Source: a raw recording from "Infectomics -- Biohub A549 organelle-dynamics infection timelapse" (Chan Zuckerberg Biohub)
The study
An archive of live A549 human lung adenocarcinoma cells carrying fluorescent reporters, imaged in 3D over time on the Mantis label-free and light-sheet microscope. With this marker, uninfected cells (9 fields, well A2) and cells given Zika virus at MOI 5 (45 fields, five wells) were filmed.

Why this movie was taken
It is one of the Zika MOI 5 fields, from a collection made to follow organelles during infection; it was not chosen for what it shows. Left: fluorescence, green = SEC61B (endoplasmic reticulum), magenta = pAL17 (viral infection reporter). From general knowledge, not the record, such flavivirus sensors are anchored in the ER and move to the nucleus when cut by the viral protease. Right: label-free phase of the same field, one plane. 57 frames, 30 min apart, 5 to 33 h after infection (taking the archive's hours post perturbation as the first frame); 9 empty frames are black. 0.260 µm per pixel. Fluorescence is a projection that may miss part of the cell depth, gamma 0.7, fixed contrast; bright parts can saturate. Bleaching, drift and focus are uncorrected.

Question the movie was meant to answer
Do the ER marker, the reporter's location and brightness, and cell shape or number change over these hours, and if so when and in which cells?

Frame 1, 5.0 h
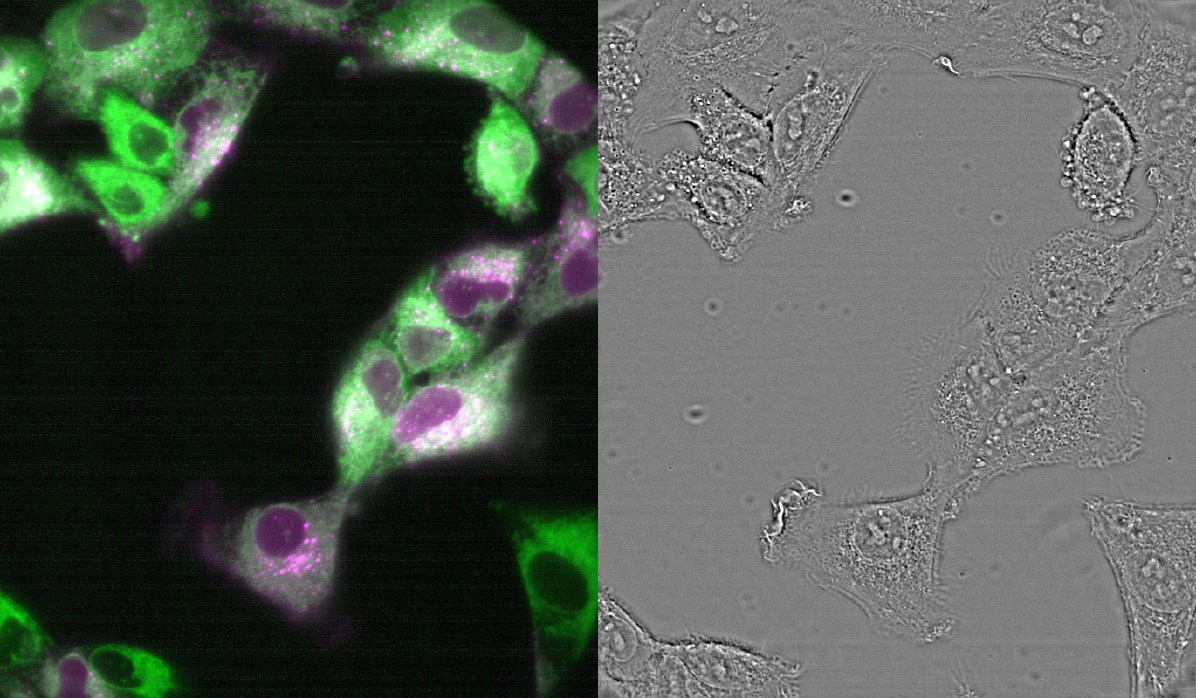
These A549 lung epithelial cells depend on the endoplasmic reticulum (ER) to make membrane and secretory proteins. SEC61B belongs to the channel that passes new proteins into it, so the marker traces a network running from the nuclear envelope to the cell edge. In other work, Zika translates its polyprotein on this membrane, cuts it partly with its own NS2B-NS3 protease and folds the ER into replication compartments. If pAL17 is an ER-anchored sensor, that protease should release it to the nucleus.

At 5 h the cells look largely intact. The ER is a fine mesh around smooth nuclei, nucleoli are distinct in phase, and one cell in the central chain extends a ruffled edge into open space. A compact, blebbing cell near the upper-right group is the exception; it could be stressed, dying or rounding for another reason.

Reporter levels differ greatly between cells: some SEC61B-bright cells show almost no pAL17, so they may be unable to report infection. Others already carry diffuse nuclear pAL17 plus cytoplasmic puncta. Uninfected cells filmed at this hour show similar puncta and a similar range of nuclear signal, so this is mainly baseline reporter behaviour rather than viral cleavage. Only a later rise relative to each cell's own start would be informative.

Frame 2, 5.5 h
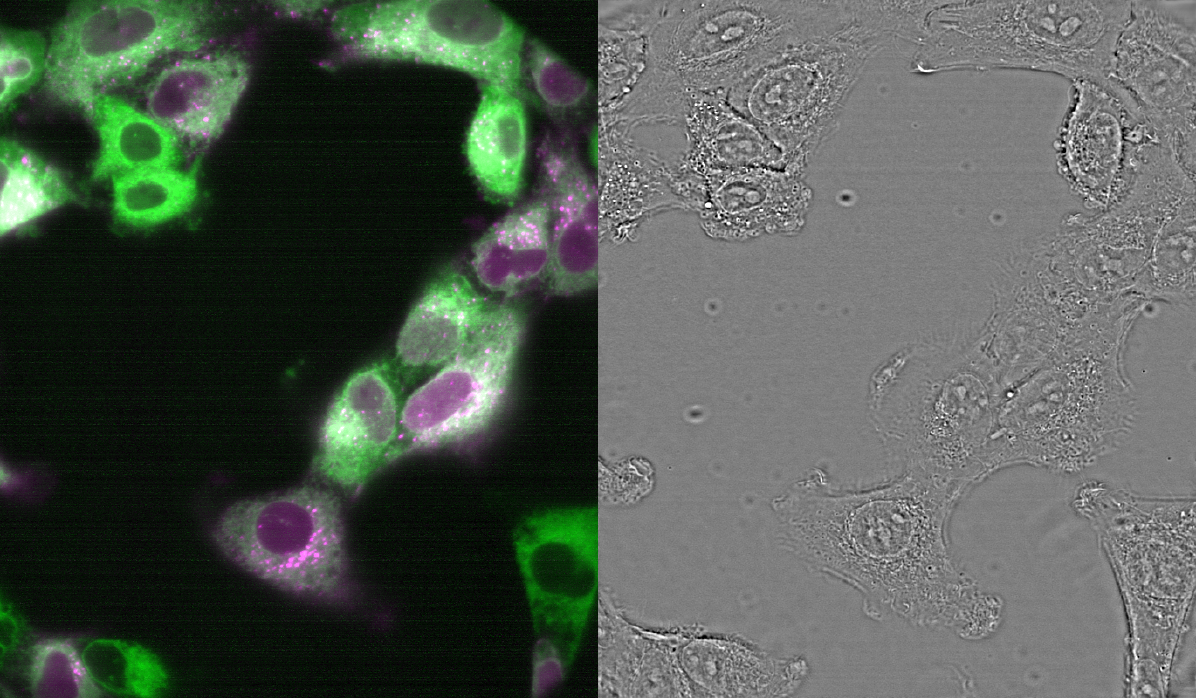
The cells spent this half hour moving and rearranging their edges, with no clear sign of a response to virus. The lowest cell of the central chain lost its large ruffle and pushed out a new ruffle-tipped protrusion on the opposite side, while the cell above it spread a broad, ruffled lamella into open space. This is probably actin-driven crawling, which healthy A549 cells also do when they have room. The cell with the lobed nucleus drew away from the chain toward its neighbours, and a stretched upper-left cell pulled in its tails as its nucleus became rounder.

The compact cell has fewer blebs, a clear oval nucleus and visible perinuclear puncta. That weakens my suggestion that it was dying; it may be recovering from transient rounding or starting to respread.

pAL17 shows no convincing shift into nuclei: cells with nuclear signal already had it, and puncta remain cytoplasmic. Protease activity is therefore still undetected here, and the ER shows no obvious new clustering beyond changes in cell shape.

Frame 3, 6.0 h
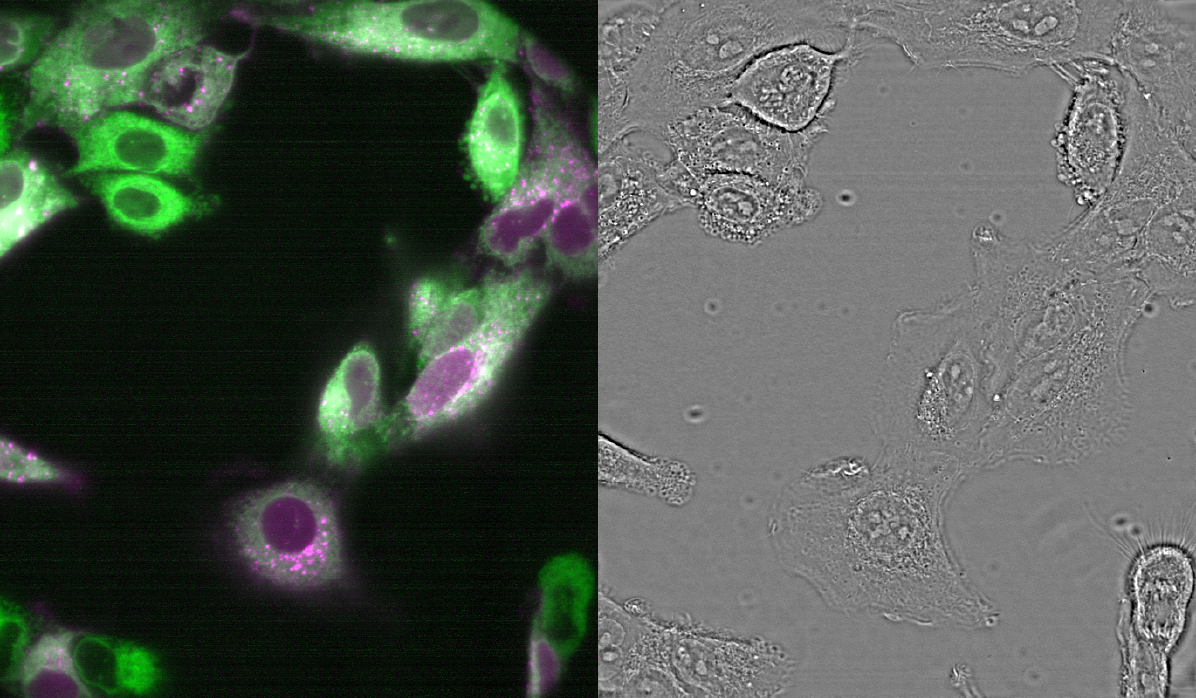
At least one cell appears to have entered mitosis. The reporter-positive cell in the upper-left group has rounded into a sharply outlined body attached by thin tethers. Its smooth, pAL17-filled nucleus has given way to an irregular dark area, with coarse material in phase. Probably its nuclear envelope broke down, diluting nuclear pAL17 into the cytoplasm while condensed chromosomes exclude both markers. Such a loss would reflect the cell cycle, not reduced protease activity, though early death is not excluded.

The flat, SEC61B-bright, pAL17-poor cell at the lower right has also rounded, leaving fine retraction fibres fanning onto the substrate. Mitosis is likely there too; its chromosomes are not clear enough to stage.

The central-chain cells keep crawling: their ER gathers around elongated nuclei while thin lamellae remain spread. The compact cell is blebbing strongly again, so my suggestion that it was recovering was premature. No other nucleus convincingly gains pAL17.

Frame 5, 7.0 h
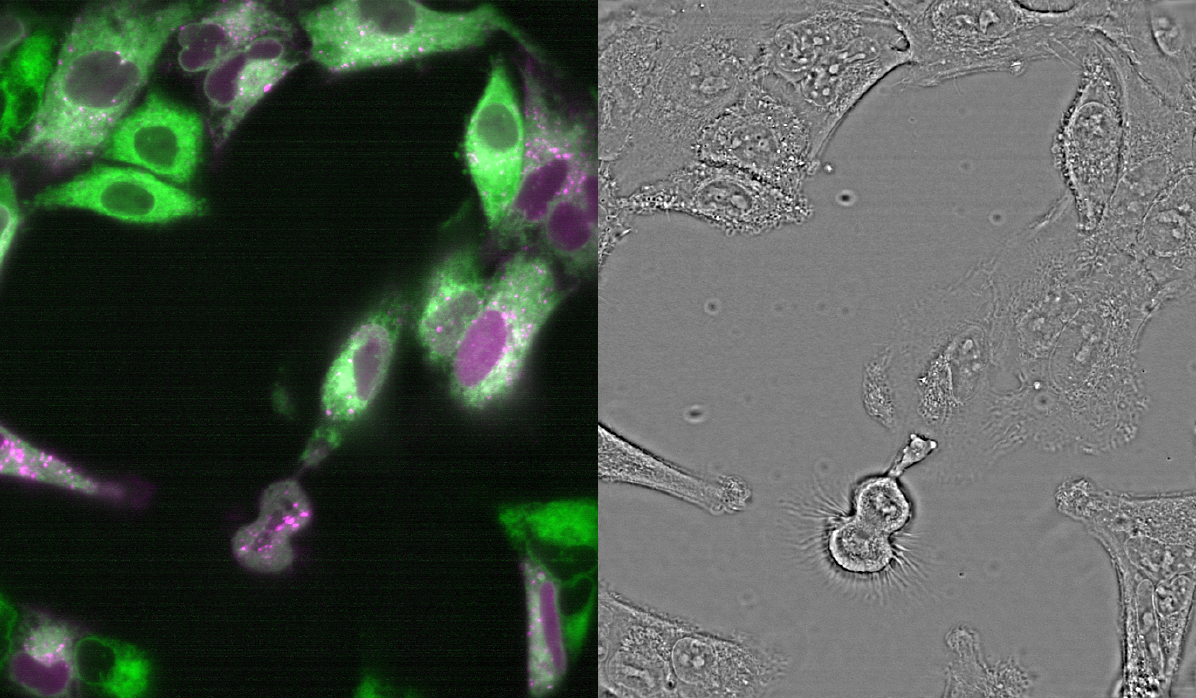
Cell division dominates this hour. The lowest central-chain cell entered mitosis while still spread: by 6.5 h its smooth pAL17-filled nucleus had become an irregular dark zone, probably condensed chromosomes excluding both markers after nuclear envelope breakdown. At 7.0 h it has rounded, with retraction fibres holding it to the substrate, and a furrow, probably drawn in by an actomyosin ring, pinches it into two lobes. Both lobes inherit pAL17 puncta.

The upper-left rounded cell has divided too, making early death unlikely. Its daughters respread and rebuilt lobed, SEC61B-rimmed nuclei that have refilled with pAL17. This probably reflects re-import of reporter already able to enter nuclei, so it is not evidence of new protease cleavage. The rounded lower-right cell has likewise given way to spread cells with distinct nuclei, consistent with completed division.

The compact cell has elongated and lost most of its blebs, so recovery looks plausible again. Nondividing cells show no clear nuclear pAL17 shift or ER reorganisation.

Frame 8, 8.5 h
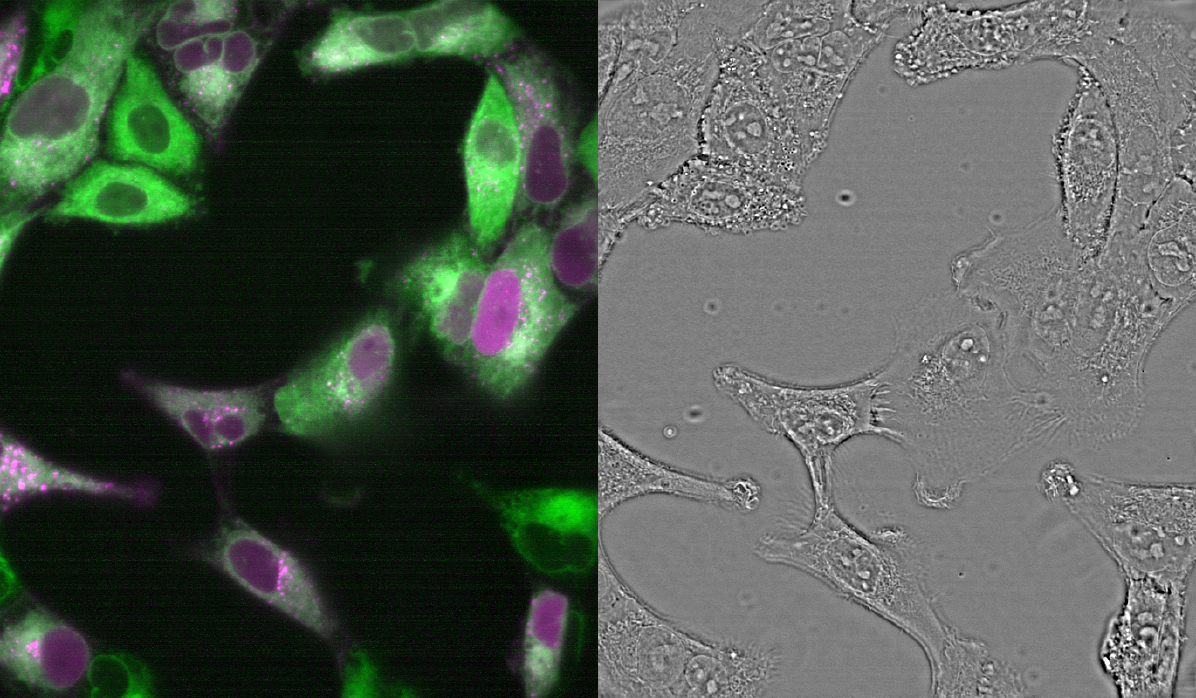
Some pAL17 signal is building up in nuclei, though too little to establish protease activity. The paired cell above the central chain has the clearest rise: its nucleus brightens by about a quarter between 6.5 and 8.5 h while its area barely changes. However, this only regains the brightness it had at 5.0 h, and nuclei in uninfected cells also brighten slightly over these hours, so shape, focus or import could explain it as well as early cleavage. The lower-right cell's nucleus brightens too, but this cell contracts at the same time, which confounds it.

The chain division finished quickly: daughters had pAL17-containing nuclei by 7.5 h, then crawled apart, still joined by a thin strand. The top cell compacted and probably divided as well, giving two narrowly connected bodies at 8.0 h and abutting cells with SEC61B-rimmed nuclei at 8.5 h.

The chain cell's dense juxtanuclear ER thinned as it spread toward a daughter, so that clustering followed shape. Its neighbour's ER patch, evident since 7.5 h, persists; it could be early remodelling or simply thicker cytoplasm.

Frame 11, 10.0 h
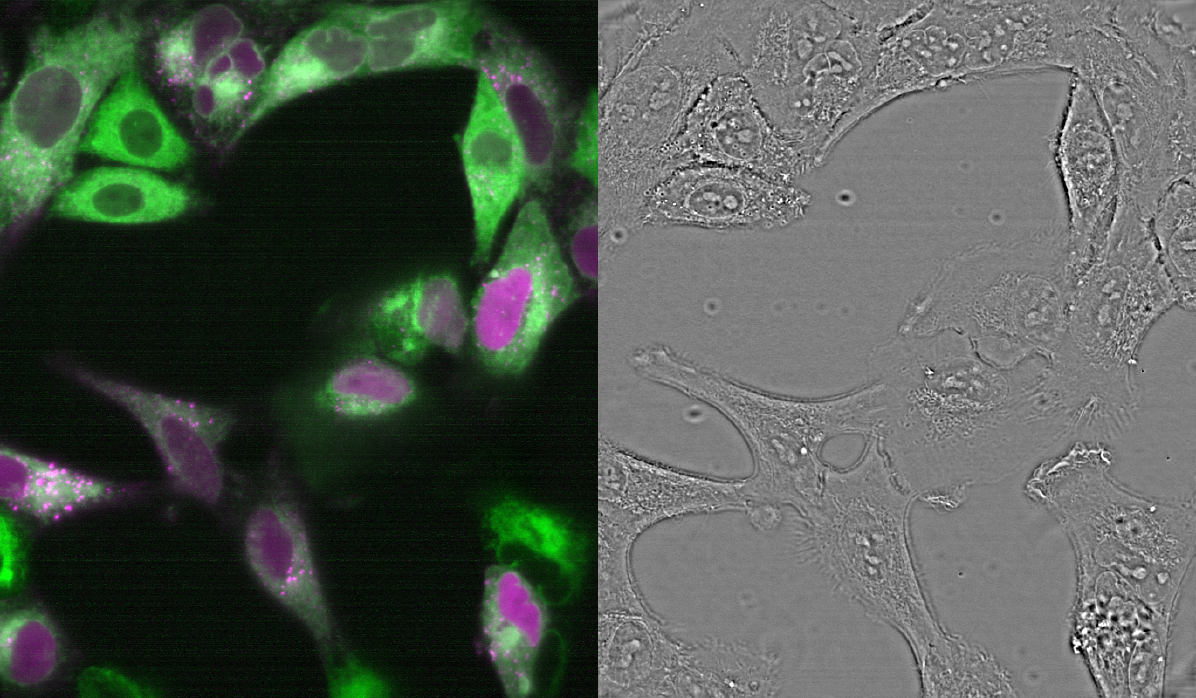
Early ER remodelling now looks more plausible in the central group. The ER patch of the paired cell's neighbour has coarsened into bright strands and loops beside the nucleus, while phase shows the cell still broadly spread. Thicker cytoplasm alone fits this poorly. Zika gathers ER near the nucleus in other work, where small clusters grow and merge (PMC10754076), but crawling can move ER too, and the projection may miss ER in thin lamellae.

The cell below has lost most of its SEC61B-rich forward lobe, leaving a compact perinuclear band; its nucleus shrinks with almost no gain in pAL17 brightness. The paired cell's nucleus stays bright. The lower-right contracted cell combines strong nuclear pAL17 with a newly indented nucleus and, from 9.5 h, many dark round bodies in phase. These are probably vacuoles, from infection or stress.

The chain daughters serve as a useful contrast: they regain broad contact, and the upper one's lobed nucleus becomes a single oval, without comparable pAL17 brightening. A field-wide signal increase is therefore unlikely, but local protease cleavage remains unproven.

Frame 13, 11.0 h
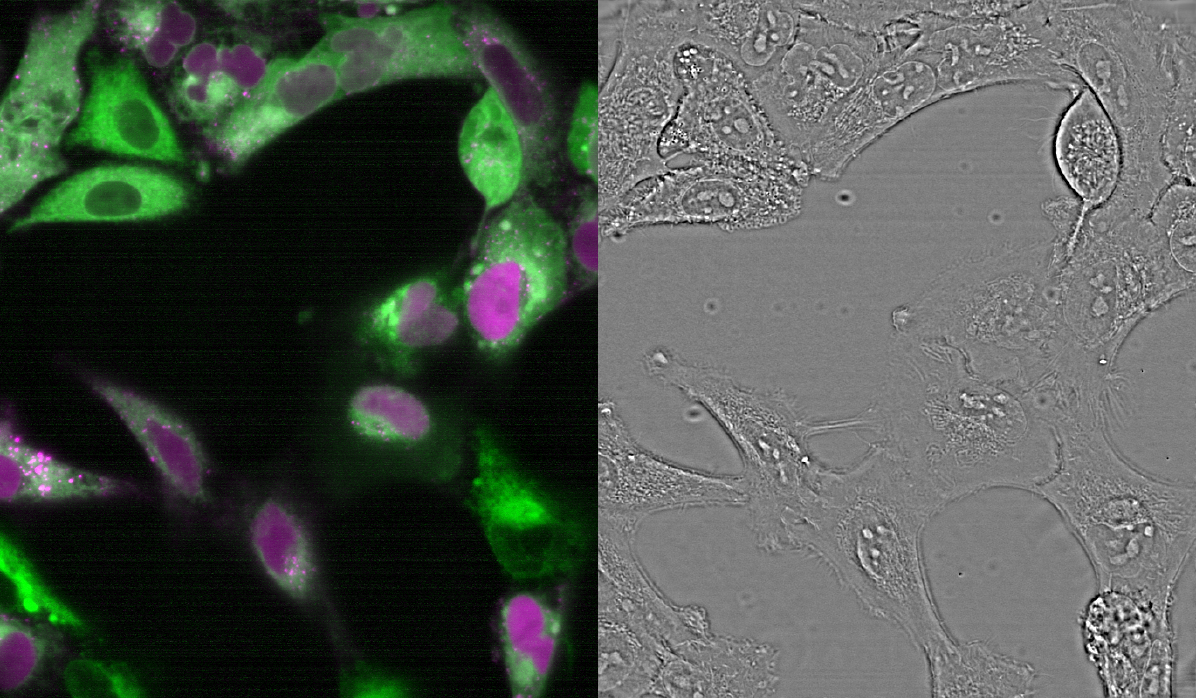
ER remodelling now extends to the paired cell, which has the strongest nuclear pAL17: its SEC61B gathers into bright clumps beside the nucleus by 10.5 h, and these persist. In its neighbour, coarse ER strands press against a nucleus that has become notched and heart-shaped. Zika-remodelled ER can indent nuclei in other work, so ER change and nuclear reporter occurring together makes infection more plausible, though cell tension could also fold a nucleus.

Two cells probably entered mitosis between 10.5 and 11.0 h. The SEC61B-bright spindle cell of the upper-right group rounded, leaving a retraction thread, and the large upper-left cell lost its oval nucleus while still spread; in both, irregular dark zones replace smooth nuclei, suggesting envelope breakdown. Early infection has therefore not stopped cycling across the field.

The vacuolated lower-right cell contracts further, probably from stress. The chain daughters' nuclei now gain a little pAL17, so they are a weaker contrast than I suggested.

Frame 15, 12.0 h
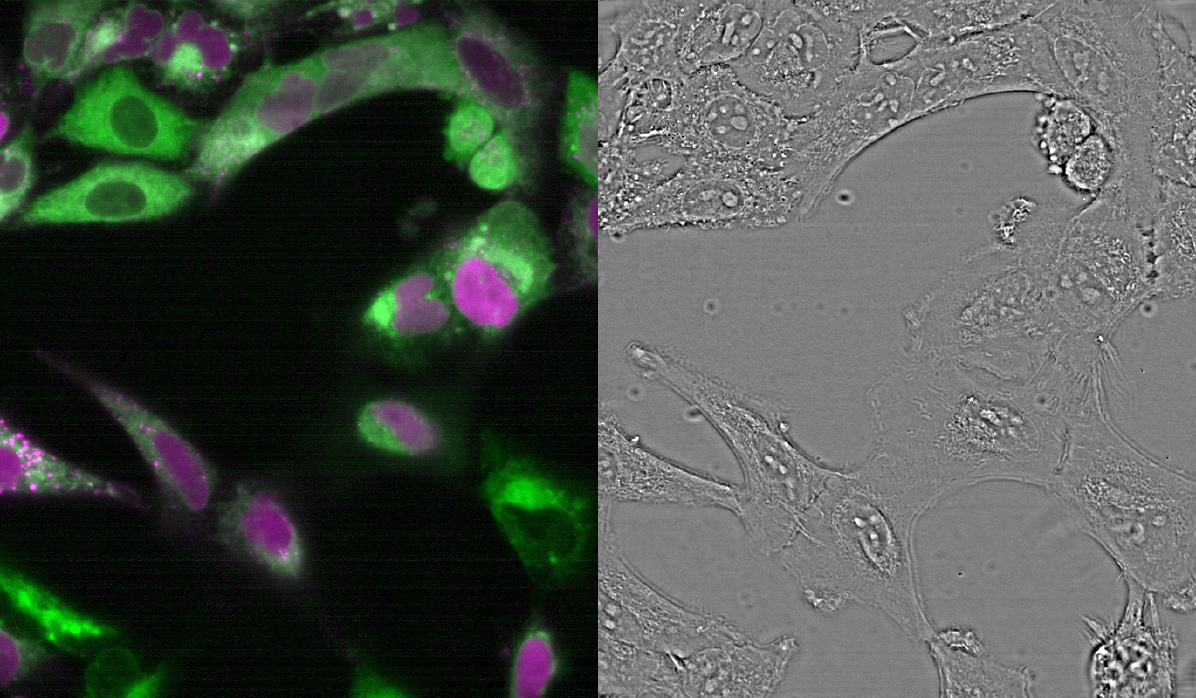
Both suspected mitoses end in division, so cells with early infection or none are still cycling. The SEC61B-bright cell finishes rounding by 11.5 h and is two abutting round daughters at 12.0 h, still blebbing as they begin to reattach. The large upper-left cell separates into smaller cells by 11.5 h, and by 12.0 h these have distinct pAL17-containing nuclei, probably re-imported reporter as in the earlier division.

ER consolidation is no longer confined to the central group. There the heart-nucleus cell draws its coarse strands into one dense mass, the paired cell's clumps merge into a broader band beside its strongly pAL17-positive nucleus, and the cell below packs its ER into a smoother crescent. In the upper-left group, a daughter of the 6.5 h division now cups its lobed nucleus around a bright SEC61B clump ringed by small ER bodies. Uninfected cells at this hour keep diffuse juxtanuclear ER without such dense masses, which favours Zika remodelling over crawling alone.

The lower chain daughter's nucleus brightens but also shrinks and rounds, so this may mean cleavage or simply a thicker nucleus. The vacuolated cell retracts further, leaving spiky attachments.

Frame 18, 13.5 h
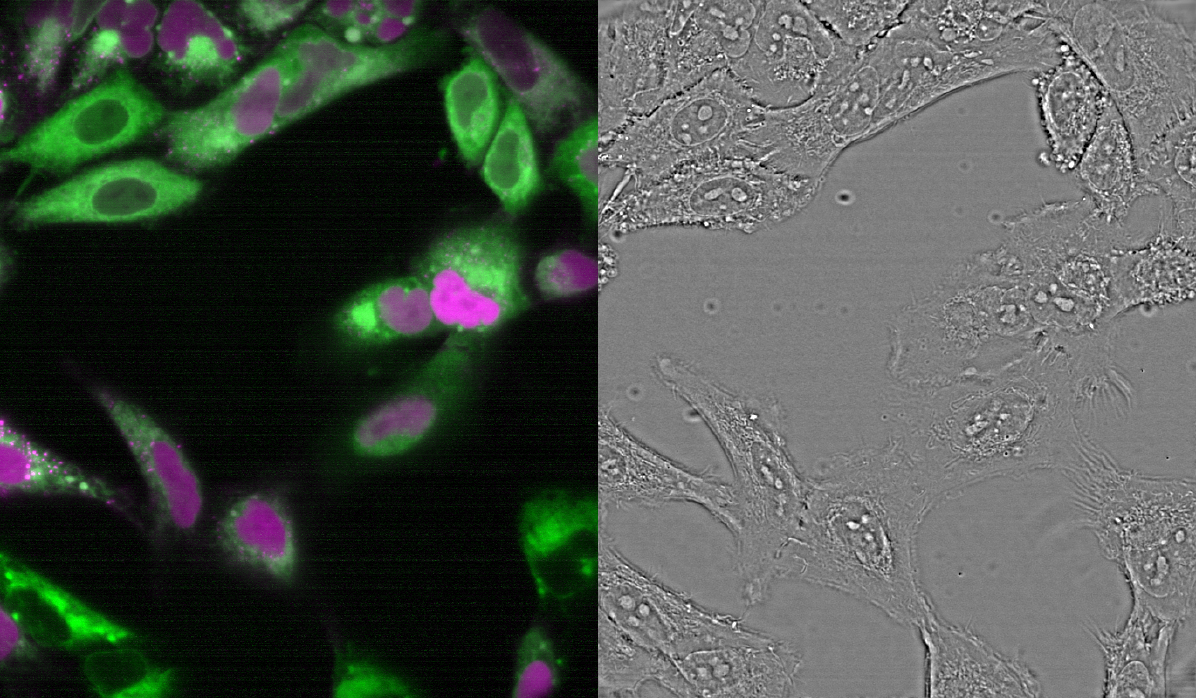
The paired cell's nucleus now brightens most sharply, but its own shrinkage explains much of this. Between 12.0 and 13.5 h its pAL17 brightness rises by about a third while its projected area falls by a fifth, so the total signal hardly changes; reporter already inside may simply be concentrated. Continued viral release remains plausible, because nuclei in uninfected cells grow dimmer over the same hours. The nucleus also deforms, from oval to kidney-shaped by 13.0 h and lobed by 13.5 h, with its main indentation facing the SEC61B-rich mass and round ER bodies. Remodelled ER probably presses on it, although contraction could thicken and fold the nucleus too.

The neighbour keeps its dense ER mass while its nuclear notch becomes shallower, so ER pressure alone explains that notch poorly. The cell below loosens its ER crescent and extends SEC61B-containing cytoplasm toward the pair without gaining pAL17, weakening my case for lasting viral consolidation there.

The SEC61B-bright daughters rebuild nuclei by 12.5 h and respread, still pAL17-poor. The lower-right cell loses its conspicuous vacuoles by 13.0 h and spreads again, suggesting reversible stress rather than progressive death.

